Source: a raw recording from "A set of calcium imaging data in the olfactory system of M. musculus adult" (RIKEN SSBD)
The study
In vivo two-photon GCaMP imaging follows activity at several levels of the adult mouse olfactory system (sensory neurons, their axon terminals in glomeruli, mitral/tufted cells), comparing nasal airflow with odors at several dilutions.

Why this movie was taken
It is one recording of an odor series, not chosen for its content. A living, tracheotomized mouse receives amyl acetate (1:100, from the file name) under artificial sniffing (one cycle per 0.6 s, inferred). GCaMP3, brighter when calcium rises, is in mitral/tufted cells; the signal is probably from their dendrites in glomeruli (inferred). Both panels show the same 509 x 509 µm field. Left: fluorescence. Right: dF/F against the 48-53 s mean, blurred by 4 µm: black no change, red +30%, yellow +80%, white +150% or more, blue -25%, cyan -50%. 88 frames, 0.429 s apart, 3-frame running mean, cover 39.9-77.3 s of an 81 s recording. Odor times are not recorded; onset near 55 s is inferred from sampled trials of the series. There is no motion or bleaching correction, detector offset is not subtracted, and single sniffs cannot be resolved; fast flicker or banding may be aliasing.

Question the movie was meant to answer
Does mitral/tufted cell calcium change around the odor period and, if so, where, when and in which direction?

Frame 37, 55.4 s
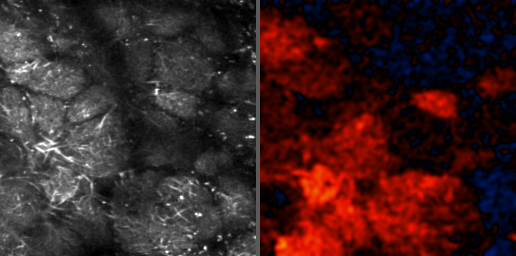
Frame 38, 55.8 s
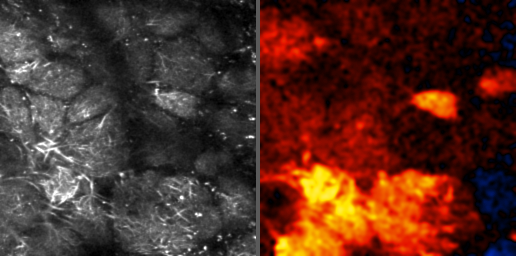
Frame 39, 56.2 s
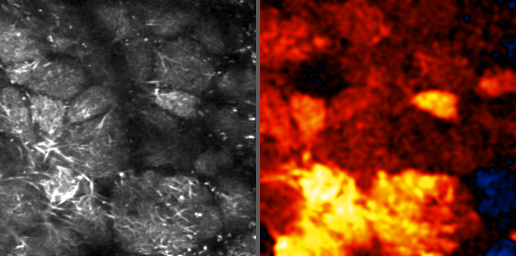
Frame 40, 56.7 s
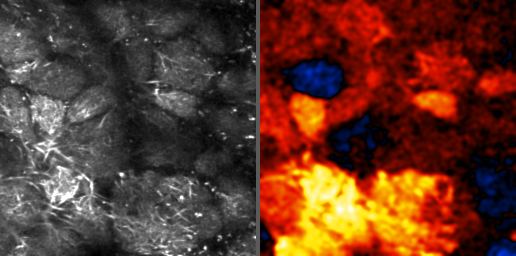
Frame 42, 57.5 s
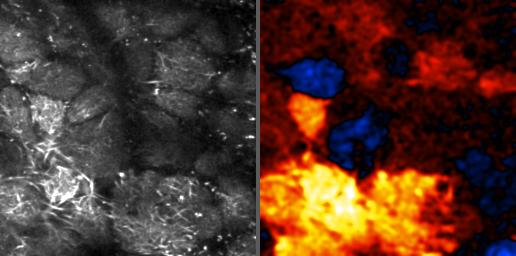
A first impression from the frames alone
The same glomerulus is late to start and does not stop: slow odor access or a mucus metabolite?. Seen: at 55.4-55.8 s much of this territory is near or slightly below reference while adjacent glomeruli rise; it reaches about 60% at 57.5 s, drops less than its neighbours at the switch, and holds about 36-45% to 76.4 s with the sniff beat, then about 29% at 77.3 s. Inference: a high-affinity receptor would explain lateness in stopping but should start early, so affinity alone fits poorly. Slow odor access to and clearance from its part of the epithelium would give both. Another possibility is a product: nasal mucus enzymes are known to hydrolyse esters, so the receptor could respond to an alcohol made from amyl acetate. Slow network excitation or early inhibition followed by disinhibition could also contribute.

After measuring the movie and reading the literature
One smell-map spot starts late and lingers
In one mouse smelling amyl acetate, one of eight measured active spots in the brain's smell map rose about half a second to one and a half seconds later than the others and was still active eight to nine seconds after its fast neighbours had switched off, in three trials of three, but the recordings cannot say whether the nose or the brain causes this.

The deciding tests (sensory terminals, esterase inhibition, pentanol or acetic acid, faster clearance) could not be run, and the one indirect test of a nasal cause failed. What follows is a confirmed observation without an established cause.

When amyl acetate reaches this mouse, four fast excited regions low in the field are half-risen by 55.5-55.9 s, and near 67 s three of them fall close to baseline within about 1.5 s. One glomerulus at the lower-left edge rises as a ramp, half-risen at 56.6-57.2 s and peaking at 59.7-61.0 s, then keeps about three quarters of its pre-switch level. Among eight measured excited regions it alone combines the two, in three trials of three, in all four of its quadrants. Its first rise lags the four fast regions by 0.6-1.0 s but the triangular glomerulus by only 0.3-0.4 s; the rest is slow climbing. The reader's dip at onset is not supported.

Persistence alone is not unique. The large right glomerulus retains 41-46% and a dendrite bundle 38-52%, and both rise early. Across the field, lateness does not predict persistence.

The display decoding is approximate, but both panels agree on timing. Frame averaging and the dF/F display act on all regions alike, and sampled drift is at most 0.1 pixel. The excerpt ends 8-9 s after the neighbours fall, so full duration is unknown.

The lingering activity carries a 0.65-0.67 Hz rhythm, the expected alias of the 0.6 s airflow cycle. It is almost absent before odor and about as large after odor as during it; in the round neighbour it vanishes. That could mean odorant remaining in the nose. But its phase, far from the round neighbour's, lies close to that of three of five regions that odor does not strongly excite and that follow airflow anyway; the other two differ by 2-3 rad. Ordinary airflow drive on a persistently excited glomerulus would look the same.

Slow peripheral drive (45%) and bulb dynamics (42%) are therefore close to even. Mitral cells with slow rise and slow decay are known (PMC4219419). Within the peripheral share I give a metabolite 10%: rat olfactory carboxylesterases hydrolyse isoamyl acetate, but inhibiting them raised the epithelial response, as clearance would predict. Simple high affinity should start early and fits poorly.

The nearest opened glomerular result, PMC6397951, already shows glomeruli active after odor and others rising slowly past offset. What remains new is one repeated pairing in one glomerulus, with the beat continuing. The likely source paper was not readable and may plot it.

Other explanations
Bulb circuit dynamics (mitral-type slow rise and decay, inhibition then release, persistent excitability expressed with airflow): about 42%. For: PMC4219419 reports mitral cells with slow rise and slow decay and onsets of 0.5-2 s in long odors, beside fast tufted cells; the airflow-phase match to 3 of 5 regions. Against: the whole territory behaves alike (4 of 4 quadrants), and no early dip repeats. Untested: needs sensory terminals.

Esterase product as ligand: about 10%, inside the peripheral 45%. For: rat olfactory carboxylesterases hydrolyse the close relative isoamyl acetate. Against: inhibiting them raised the EOG, as for clearance. Untested here.

High-affinity receptor seeing residual odor: about 8%, inside the peripheral 45%. For: explains late stopping. Against: should start early; no early transient at 0.43 s sampling with a 3-frame mean, which could hide a brief one.

Artefact of indicator, motion, bleed-through or processing: about 3%. Against: neighbours with the same indicator and processing fall near baseline within about 1.5 s; shifts are small; the beat is out of phase with the adjacent round glomerulus, so bleed-through is not the main source.

The remaining 10% is mixed or unidentified causes. Odor lingering in the delivery line cannot act alone, since most neighbours switch off sharply.

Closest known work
PMC6397951 (opened), nearest at glomerular level: same: glomerulus-specific time courses, with some glomeruli active long after the odor and others rising slowly and peaking after offset; differs: wide-field mixed-cell signals, free breathing, no airflow beat, and the passages read do not follow one glomerulus late at both ends across trials.

PMC4219419 (opened), nearest in cell class: same: mitral cells with slow rise and slow decay in 15 s odors, onset 0.5-2 s, beside fast tufted cells; differs: individual cells, not a whole glomerular territory.

PMC3608737 (opened): rat olfactory carboxylesterases hydrolyse isoamyl acetate; inhibition raises EOG; differs: no glomeruli.

PMC5579037 (opened): cites Nagashima and Touhara 2010 on ester and aldehyde conversion in mouse mucus, and shows CYP conversion altering a receptor response; differs: no bulb time course.

PMC6634842 (Nagashima and Touhara 2010; not openable): closest for the metabolite idea, unread.

PMC3578271 (opened): OFF responses to isoamyl acetate in juxtaglomerular cells; differs: transient, starting at offset.

PMC9352350 and PMC3610170: opened; no matching glomerulus in the passages read.

Left as new: only the repeated pairing of late rise and persistence in one glomerulus with the airflow-rate beat continuing after offset.

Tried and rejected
A field-wide rule that late starters persist: rejected; rho 0.16, 0.02, 0.05 over 57-59 blocks, none significant. The triangular glomerulus is late too but falls below baseline after offset.

The post-offset beat as proof of a nasal cause: rejected after a check. The baseline phase of the late glomerulus is not usable (R2 0.02-0.16).

Early suppression before the rise: not consistent across trials.

Complete silence until the neighbours peak: rejected; it passes 10% of peak at 55.80-55.93 s.

Processing: the 3-frame mean keeps 19% of a 0.66 Hz signal and does not invert its sign, so it cannot create the phase difference, though true beat size is unknown. The mean smears rises over about 0.9 s for all regions alike and cannot make one region later. Raster row timing differs by only 18 ms between the late and round regions. dF/F projection cannot explain persistence, which also shows in raw post-minus-baseline images. The excerpt ends before recovery, so true duration is unknown.

Carry-over between trials: reference fluorescence 0.254, 0.245, 0.248, assuming shared display scaling and file order.

